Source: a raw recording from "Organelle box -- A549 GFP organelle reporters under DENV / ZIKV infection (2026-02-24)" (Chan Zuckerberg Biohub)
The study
Live A549 human lung adenocarcinoma cells, each well carrying one GFP-tagged organelle marker, were imaged in 3D every 6 h on a spinning-disk confocal, either uninfected (two wells), with dengue virus or with Zika virus.

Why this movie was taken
It is one of 9 dengue fields with this marker, all from well C5; 9 Zika and 17 uninfected fields serve for comparison. Fields of one well may overlap and are not independent replicates. Nobody chose this one for what it shows. Left: GFP-tagged RAB11A, a recycling endosome marker, as a maximum projection that may not span the cells' whole depth, gamma 0.7, fixed contrast; the brightest parts can saturate. Right: label-free phase of the same field, one plane. Only 4 frames, at 0, 6, 12 and 18 h after the first; filming began a few hours after virus was added, dose not given. 0.352 µm per pixel. No channel reports which cells are infected. Cells can move, divide or detach unseen between frames, and bleaching, drift and focus are not corrected.

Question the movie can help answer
In a well given dengue virus, do the RAB11A signal, its distribution and the cells' appearance change over 18 h, and does any change differ from that in uninfected wells?

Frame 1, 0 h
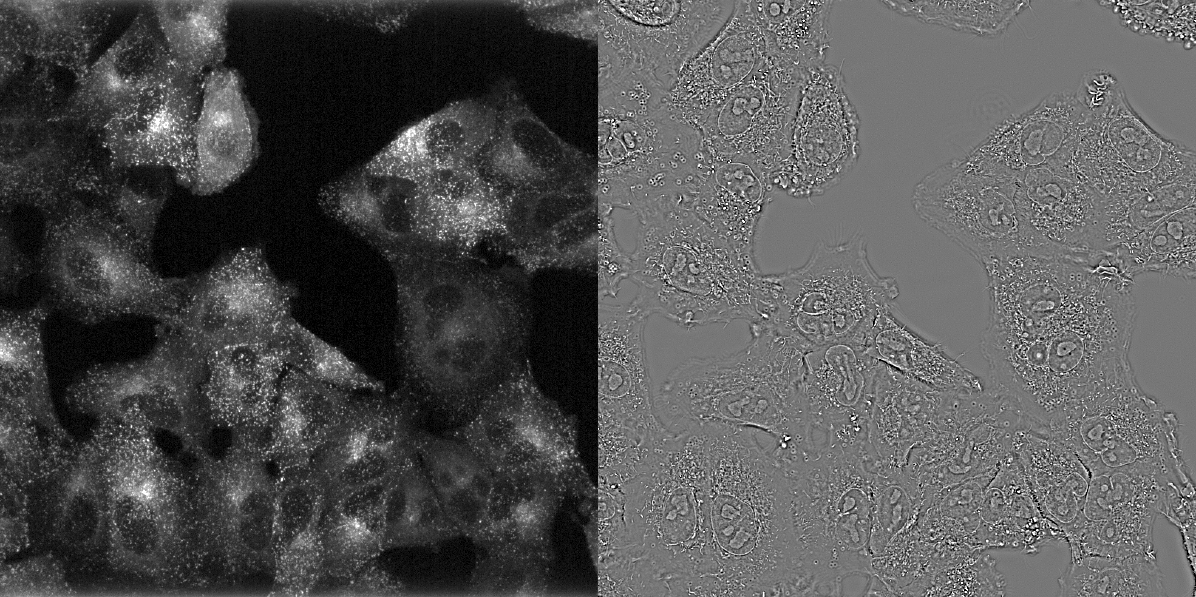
RAB11A is a small GTPase that directs recycling endosomes. In its GTP-bound form it sits on vesicles and tubules and recruits motor adaptors that return receptors and membrane to the cell surface. In its GDP-bound form it can be extracted into the cytosol. In many cells these carriers gather around the centrosome, where dynein brings them along microtubules.

These A549 cells show that arrangement: RAB11A puncta scatter through the cytoplasm and often concentrate beside the nucleus, while nuclei stay mostly dark. The haze between puncta is probably cytosolic RAB11A plus unresolved vesicles. Cells differ widely in signal already. One compact cell at an island's edge has strong haze and few distinct puncta, yet keeps a bright focus beside its nucleus; its margin is already finely beaded in phase. High expression or greater thickness could explain it, so it cannot be called infected. A large, dim cell holds two big nuclei and a smaller nuclear body, so multinucleation predates filming. Phase shows mostly flat, spread cells in islands with open gaps, with clear nucleoli and no widespread rounding or detachment.

Dengue enters through endosomes, and some strains have been reported to use the Rab22/Rab11 recycling route to uncoat [PMC4810254]. It replicates on ER-derived membranes, so it could also disturb recycling indirectly, through altered membrane traffic or cell stress. A few hours after virus addition, this is an early reference rather than a pre-infection baseline. Any later change will need comparison with the uninfected wells.

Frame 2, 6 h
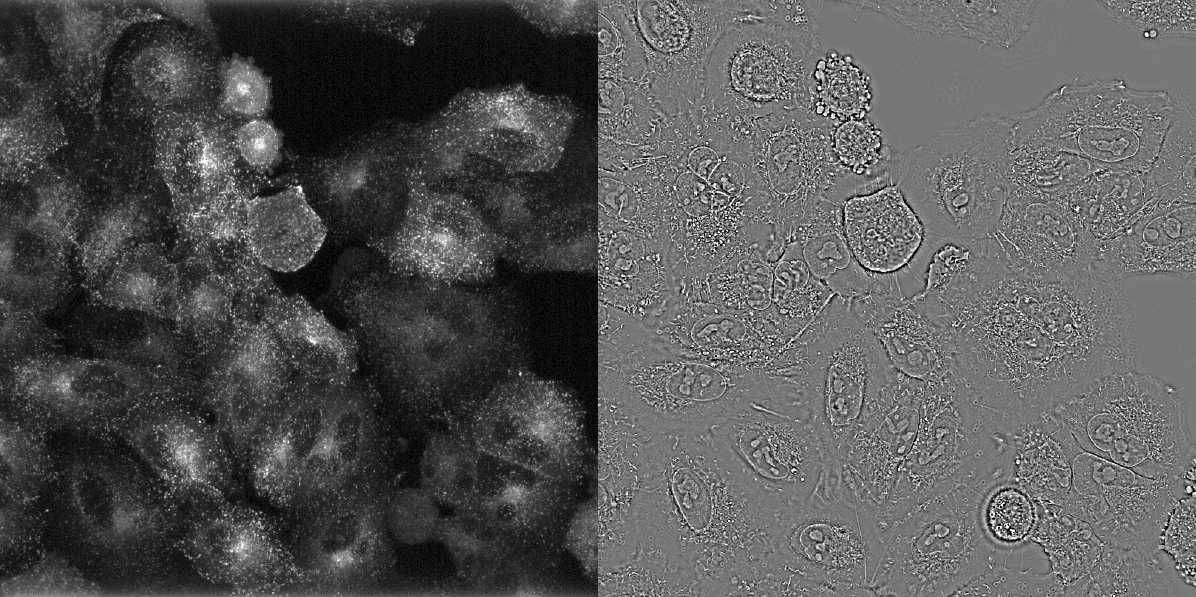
The cells are spreading and moving into the open gaps, so cell cover rises from roughly 80% to 90% of the field, while RAB11A carriers remain punctate and mostly gathered beside nuclei. The density of puncta over the cells is unchanged, so recycling endosomes show no field-wide collapse or dispersal.

The clearest changes are in a few rounded cells. Two small, touching cells now sit near where the compact, hazy cell was, each with strong haze and a compact RAB11A focus. They are probably its daughters, with endosomes regrouped at each centrosome, though division was not seen. Their knobbly surfaces exaggerate beads the earlier cell already carried, so the beading need not come from division; stress is still possible.

A larger cell nearby has contracted, leaving retraction fibres. It holds fine RAB11A puncta spread throughout with a bright rim, no central cluster and no nuclear outline in phase. It is probably entering mitosis, when recycling endosomes can disperse, though thickness or injury could mimic this. A dim, round cell elsewhere is more ambiguous. Uninfected wells at the same time also contain rounded cells with dispersed RAB11A, so such cells do not by themselves point to dengue.

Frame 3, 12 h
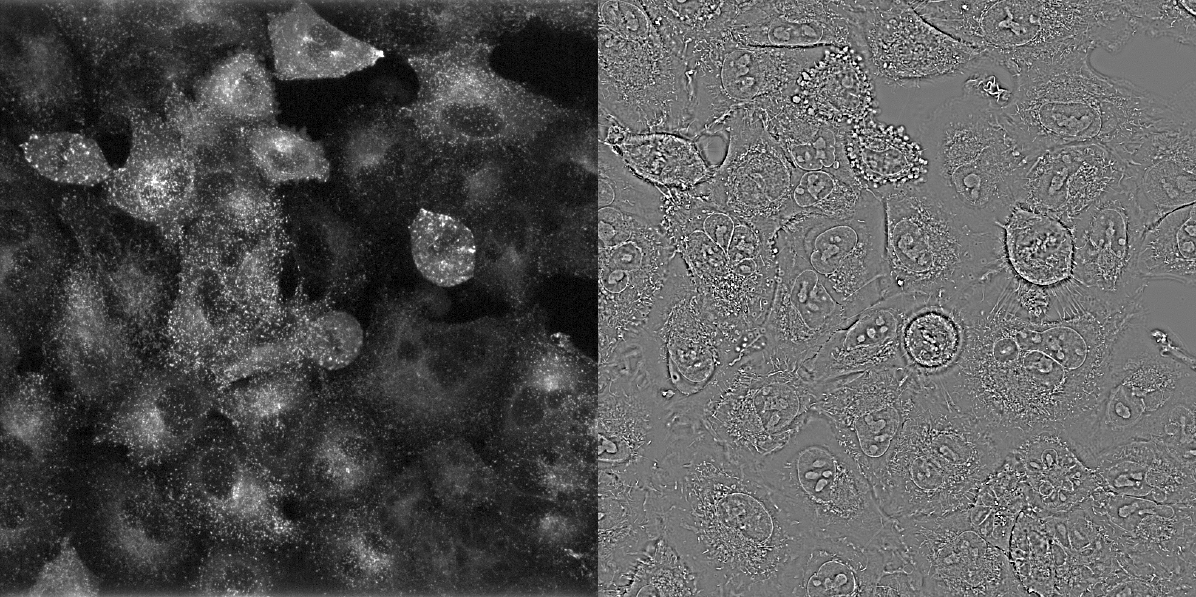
Several cells appear to be in mitosis at once while the monolayer keeps closing and most cells retain fine RAB11A puncta and a juxtanuclear cluster. Three rounded or compact cells lack a nuclear outline and instead carry a bar of coarse granules across the middle in phase, which looks like chromosomes aligned on a metaphase plate. RAB11A is low over that bar.

One of these is round and refractile, with haze and a few larger puncta. The other two carry coarse, bright puncta out to their margins, one with retraction fibres anchoring it to its surroundings. The fibre-bearing cell sits where a flat, bright cell with fine puncta and a juxtanuclear cluster lay at 0 and 6 h. It is probably the same cell, so its recycling endosomes seem to have left the cluster and gathered into larger or clumped carriers as it rounded. Division explains these cells better than stress or infection, though no DNA marker confirms it.

The two knobbly cells persist and have flattened. Each now has a dark nucleus beside its recycling endosomes, which favours daughters respreading over dying cells. The large contracted cell is no longer recognisable; it may have divided or respread unseen.

The brightest RAB11A clusters are about a fifth dimmer than at 0 h, within the scatter between cells. Average RAB11A over the cells has barely fallen since 0 h, so bleaching alone is a poor explanation; spreading or focus could contribute.

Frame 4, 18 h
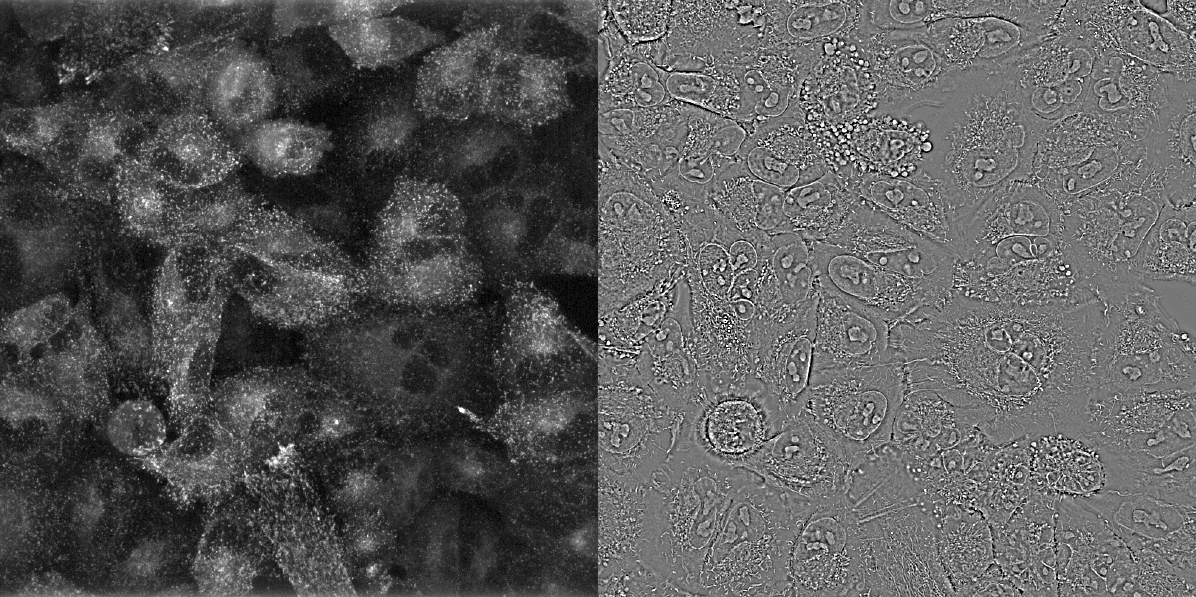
The compact cell with retraction fibres probably completed mitosis. At its site there are now two flat, touching cells with fine RAB11A puncta and juxtanuclear haze, and the coarse puncta are gone. One has a single nucleus; the other has a lobed or divided nucleus with a small body beside it, which could reflect imperfect chromosome segregation. Recycling endosomes thus appear to have redistributed and regrouped as the daughters spread, though division itself fell between frames. The other coarse-punctate cell and the refractile round cell are no longer recognisable.

A new round cell carries haze plus coarse RAB11A puncta toward its rim, with a dark stripe over a plate-like bar in phase. It is probably in metaphase, so cells are still dividing. A flat, elongated cell has entered the lower edge with RAB11A drawn into fine streaks along its length, as if carriers follow aligned microtubules; similar streaked cells occur in uninfected wells.

The two knobbly cells still carry large surface beads in phase 12 h after they became prominent, yet both keep nuclei and RAB11A. This suggests persistent blebbing or vesicle accumulation, and beaded cells also occur without virus.

Elsewhere the gaps have nearly closed, without widespread rounding or loss. Puncta density and average RAB11A are close to their starting values, but the brightest clusters stand out roughly a quarter less from their surroundings than at 0 h. The four uninfected fields compared show no consistent fall, while another field of this dengue well does. This is a lead, not a demonstrated dengue effect, because a few bright cells dominate the measure and both dengue fields share one well.

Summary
RAB11A directs recycling endosomes, which return receptors and membrane to the cell surface. In these A549 cells they form scattered puncta and often gather beside the nucleus, probably around the centrosome.

At 0 h, flat cells formed islands with open gaps, and RAB11A level varied widely between cells. By 6 h the cells had spread into the gaps, and two small knobbly cells, probably daughters, sat near the former site of a compact cell that was already finely beaded. At 12 h three rounded or compact cells carried a plate-like bar in phase, probably metaphase chromosomes, with RAB11A low over it; two of them had coarse puncta. By 18 h one of these had apparently been replaced by two flat cells with fine puncta, and a new round cell with coarse puncta looked metaphase-like. The gaps had nearly closed, while the knobbly pair kept its surface beads. Most cells retained puncta and nuclei, without widespread rounding or loss.

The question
Things change, but dengue cannot be shown to be the cause. Cell cover rose from about 80% to nearly complete, as in four uninfected fields, which reached 94 to 100%. Average RAB11A over the cells and the density of puncta ended near their starting values, so neither bleaching nor collapse of recycling endosomes dominates. Rounded cells with dispersed RAB11A, beaded cells, multinucleate cells and streaked elongated cells all occur in uninfected wells too.

One possible difference remains. The brightest RAB11A clusters stood out about a quarter less from their surroundings at 18 h than at 0 h, here and in a second field of the same dengue well, whereas uninfected fields ranged from slightly lower to about a fifth higher. A broader measure of local contrast fell in dengue and uninfected fields alike. A few bright cells dominate the narrower one, and both dengue fields come from one well. Differences in cell mix, focus or the well itself could explain it. No signal identifies infected cells, so neither a dengue effect nor its absence can be concluded, and a late or minority response could be missed.

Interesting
1. Coarse RAB11A puncta probably belong to mitosis. A flat, bright cell with fine puncta at 0 and 6 h becomes compact with coarse puncta and a plate-like bar at 12 h, then two flat cells with fine puncta at 18 h. In HeLa cells the RAB11 adaptor FIP3 is largely cytosolic in metaphase and returns to membranes around the centrosome afterwards [PMC3310825], which could release the juxtanuclear cluster. Confidence is fairly high for division, moderate for identity across 6 h gaps. Uninfected mitotic cells often look finer, but too few were seen to compare. Imaging every few minutes with a DNA marker would test it.

2. A large, dim cell right of centre holds two big nuclei and a smaller body at 0 h and several nuclei or lobes throughout, and another cell shows several apposed nuclei or lobes from 6 h. Both may be polyploid after failed cytokinesis; in HeLa cells a FIP3 that cannot bind RAB11 increases binucleate cells [PMC3310825]. Similar cells in uninfected wells, and presence at 0 h in the large cell, argue against a dengue effect. Any link to RAB11A is speculative. Membrane and DNA labels with counts across wells would help.

3. The knobbly pair carries prominent beads from 6 to 18 h without matching RAB11A-bright beads, while keeping nuclei. Persistent blebs, vacuoles or lipid droplets are possible; persistence is fairly certain, identity is not. Beaded cells in uninfected wells show that virus is not required. Membrane, lipid and cell-death dyes, plus dengue antigen staining, could separate these.

